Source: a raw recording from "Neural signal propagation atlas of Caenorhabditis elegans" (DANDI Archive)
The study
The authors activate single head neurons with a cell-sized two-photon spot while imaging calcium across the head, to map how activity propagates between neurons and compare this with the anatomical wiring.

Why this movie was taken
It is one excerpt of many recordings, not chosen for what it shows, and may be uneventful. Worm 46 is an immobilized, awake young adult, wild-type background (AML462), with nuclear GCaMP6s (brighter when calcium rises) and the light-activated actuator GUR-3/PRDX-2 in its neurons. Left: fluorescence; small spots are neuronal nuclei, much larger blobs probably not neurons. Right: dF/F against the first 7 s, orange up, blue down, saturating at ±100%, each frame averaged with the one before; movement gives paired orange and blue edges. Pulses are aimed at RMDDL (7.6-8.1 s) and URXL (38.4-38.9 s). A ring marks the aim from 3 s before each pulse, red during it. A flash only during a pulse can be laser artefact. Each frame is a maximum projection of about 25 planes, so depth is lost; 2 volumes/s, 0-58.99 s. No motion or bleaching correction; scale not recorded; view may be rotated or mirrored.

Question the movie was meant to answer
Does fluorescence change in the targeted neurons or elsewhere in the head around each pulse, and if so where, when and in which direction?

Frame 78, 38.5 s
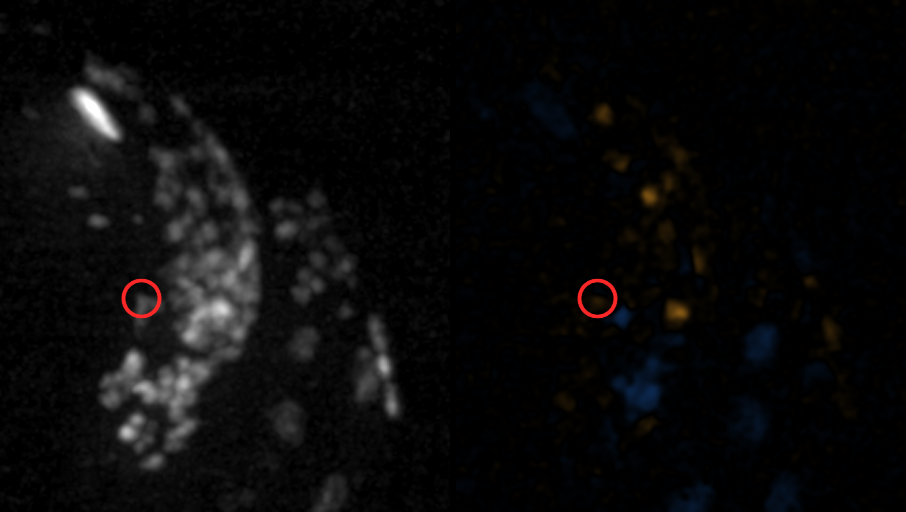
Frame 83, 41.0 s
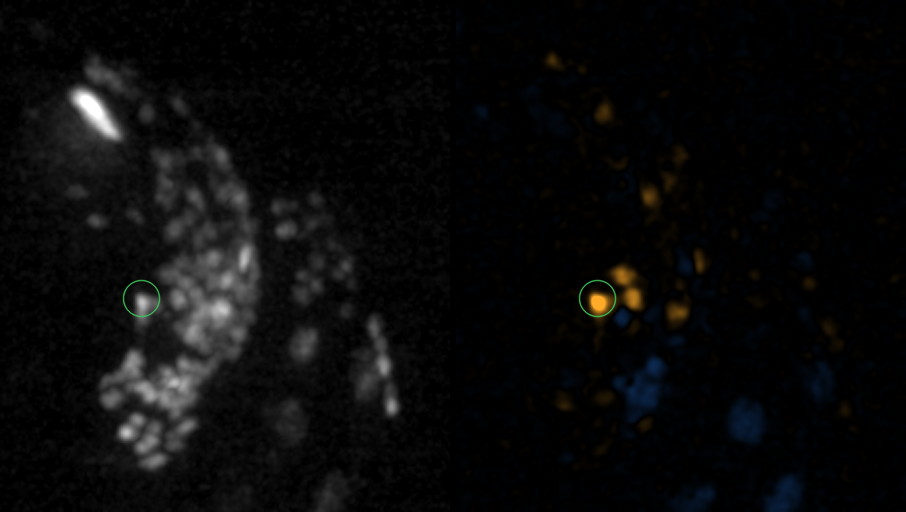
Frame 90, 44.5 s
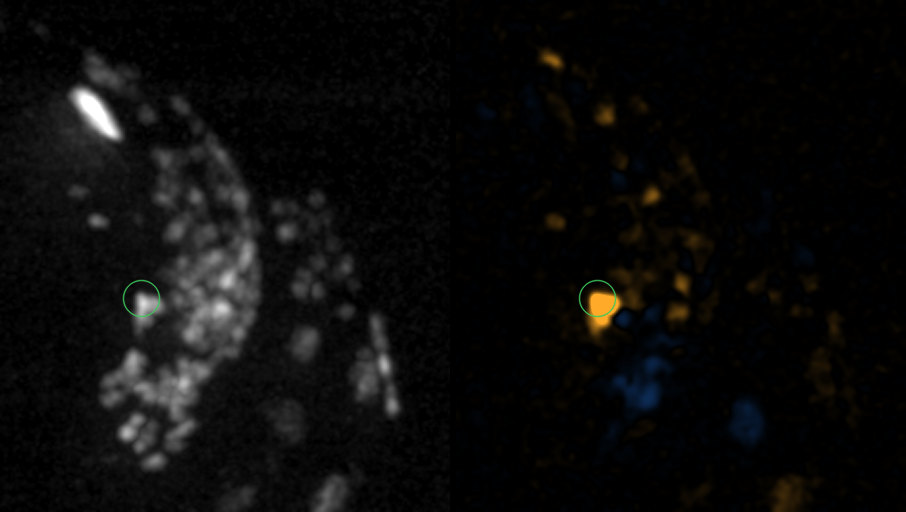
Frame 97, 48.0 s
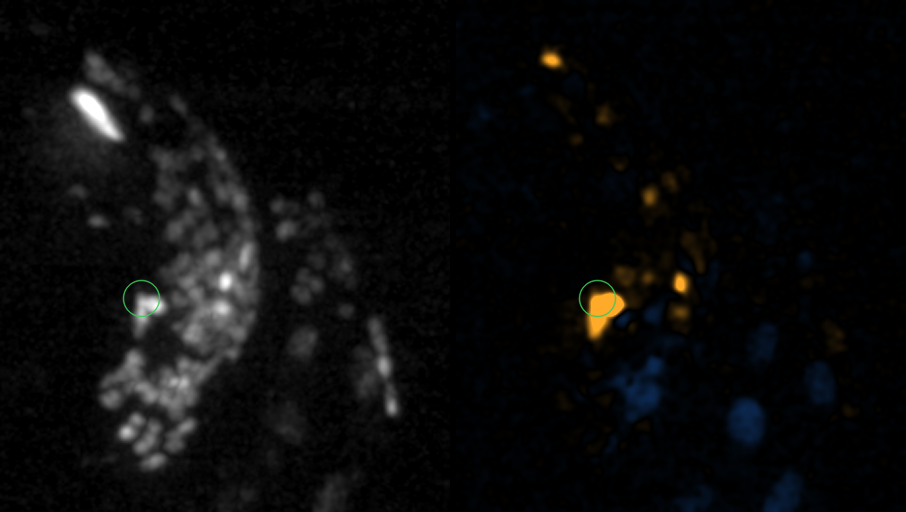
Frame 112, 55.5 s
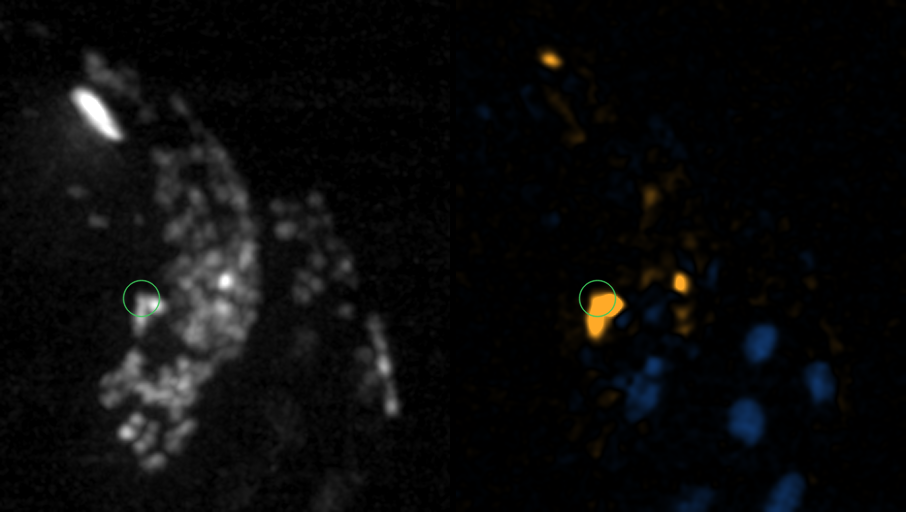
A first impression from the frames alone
Three separated nuclei surge together about 7 s after the URXL pulse. The nuclei had begun to rise at different times (about 40.5 s, 42.5 s and 43 s), but each steps up steeply between about 45.5 and 47.0 s while immediate neighbours hardly change. The wide separation and neighbour specificity argue against laser spread, glow or a simple shift. A shared delayed step could mean a network state switch, a common peptide signal downstream of URXL, or a spontaneous co-active ensemble. The nucleus beyond the elongated body also shows a faint rise around 28.5-30 s, before the URXL pulse, which leaves room for spontaneous activity. A link to URXL is inference.

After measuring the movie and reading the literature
Separate neurons ramp up after a URXL pulse
After one laser pulse at the oxygen-sensing neuron URXL, a few scattered neurons brightened over several seconds and stayed bright; a separate shared surge about 7 seconds later was not statistically established.

The tests that would tie this event to URXL, namely repeated and sham pulses, identified cells and unc-31 mutants, cannot be run here. The test of a distinct common surge was run and does not support it once the choice of cells is corrected for (p = 0.061-0.101).

What is seen is a small, lasting recruitment. URXL itself leaves baseline by 39 s, is half-way up at 40 s and stays high to the end. Four other nuclei, with the target 5 of 61 sampled positions, begin a sustained rise >60% at the pulse; such starts are nearly absent between 16 and 30 s. The three named nuclei were flat through the earlier RMDDL pulse, start at 40.0, 41.0 and 40.5 s, reach half-height at 44.0-44.5 s, and end at +451%, +122% and +184%. Nearby discs and the structure touching the farthest nucleus stay flat, so movement or glow is unlikely.

The shared surge is weaker than described. By 45 s the three had made 58-68% of their rise. They do have the largest jumps in the field shortly afterwards, steepest at 45.25-46.25 s, but none alone departs from a steady ramp plus noise (p 0.24-0.52). Jointly the coincidence looks notable (p 0.010-0.018), yet it fades when two further ramping cells are included (p 0.12-0.37).

The processing cannot create a rise at these places from nothing, since the traces come from the undifferenced left panel, without frame averaging. Maximum projection may hide the start of the RMDDL-edge rise and so steepen it, and display clipping flattens that nucleus from 47 s. The 59 s excerpt leaves the duration open and offers one URXL trial.

My reading is graded recruitment by a sustained URXL response, seen through a slow nuclear indicator; cause and route are inference. Cells touching the target may be partly hit by the laser. Spontaneous co-activity remains a serious rival: worm 104 shows a paired rise 20 s after its pulse, and onsets within 3 s of a pulse are 3 of 4 here but 0 of 11 in three other worms with known pulses. Lasting rises 4-9 s after the AQR pulse in worm 40 show slow recruitment is not peculiar to URXL.

The source paper works with responses within 30 s and cautions against reading isolated traces. Sustained URX-to-RMG activity under oxygen is known (PMC4440410). What is left as new is one trial's time courses in unidentified cells.

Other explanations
1. Distinct second event at 45.5-46.5 s (state switch or common peptide/monoamine signal). For: uncorrected joint p 0.010-0.018; RMDDL-edge and tip residuals correlate at 0.80. Against: 0 of 3 cells significant alone, corrected p 0.061-0.101, lost with five cells. About 0.15.
2. Spontaneous co-active ensemble. For: worm 104 has two nuclei rising together at 28-29 s, 20 s after its pulse; worm 33 has similar rises with unknown pulses. Against: no comparable rise in these cells over the preceding 30 s, onsets just after the pulse. About 0.25.
3. Direct off-target excitation. Possible for the adjoining nucleus and tail (about 0.25 each, inference); unlikely (<0.05) for those 85 and 248 enlarged px away, which also start later than the target.
4. Spill or overlap in the projection. The target is flat from about 42 s while the adjoining nucleus climbs to 48 s as a resolved spot, so spill is <0.05 as the cause. Maximum projection can hide the early rise of a dim nucleus under a brighter one and steepen its onset: plausible for the RMDDL-edge nucleus (base 41), little for the other two (base 7-11).
5. Motion, focus or glow: flat controls and touching structure. <0.05.
6. Pumping or whole-animal movement: right-hand blobs brighten at 40-46 s, but also did at 0-8 and 34-38 s without these nuclei changing. <0.1.

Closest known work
Nearest opened: PMC10632145 (passages). Same dataset and kind of result: delayed activity after stimulating one neuron. Differs: this trial and its followers are not described in the passages read. 
PMC4440410 (passages): URX tonically activates RMG, with sustained RMG calcium at high O2, gap junctions and reciprocal synapses. Same: lasting follower activity. Differs: oxygen stimulus, mostly npr-1 animals, identified cells; no multi-cell ramp over seconds in the passages read. 
Left as new: only this one-trial list of unidentified URXL followers and their time courses. 
Abstract only: PMC5120884 (RID, slow peptidergic state control), PMC7615469 (peptide connectome), PMC10942262 (spontaneous ensembles, the rival).

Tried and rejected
Rejected: motion, repeated frames, spill from the target; a discrete step in single cells and, after selection correction, jointly. 
Corrected: I first wrote that only the bright body clips; a check shows clipping in the RMDDL-edge and adjoining nuclei from 47 s. Checks were run on these values, so plateau shapes there are approximate. 
Little weight: BIC favoured ramp-plus-step for the RMDDL-edge cell (131.9 to 126.3) but not for the adjoining or tip cells; the same model gave a negative step in the target. 
Not used: the late-rise count at pseudo-pulse times in a check, confounded by pulsating blobs; replaced by a check, whose look-ahead also flags windows from 32-36 s. 
Not possible: 3D tracking, cell identity, repeated URXL or sham pulses, unc-31.

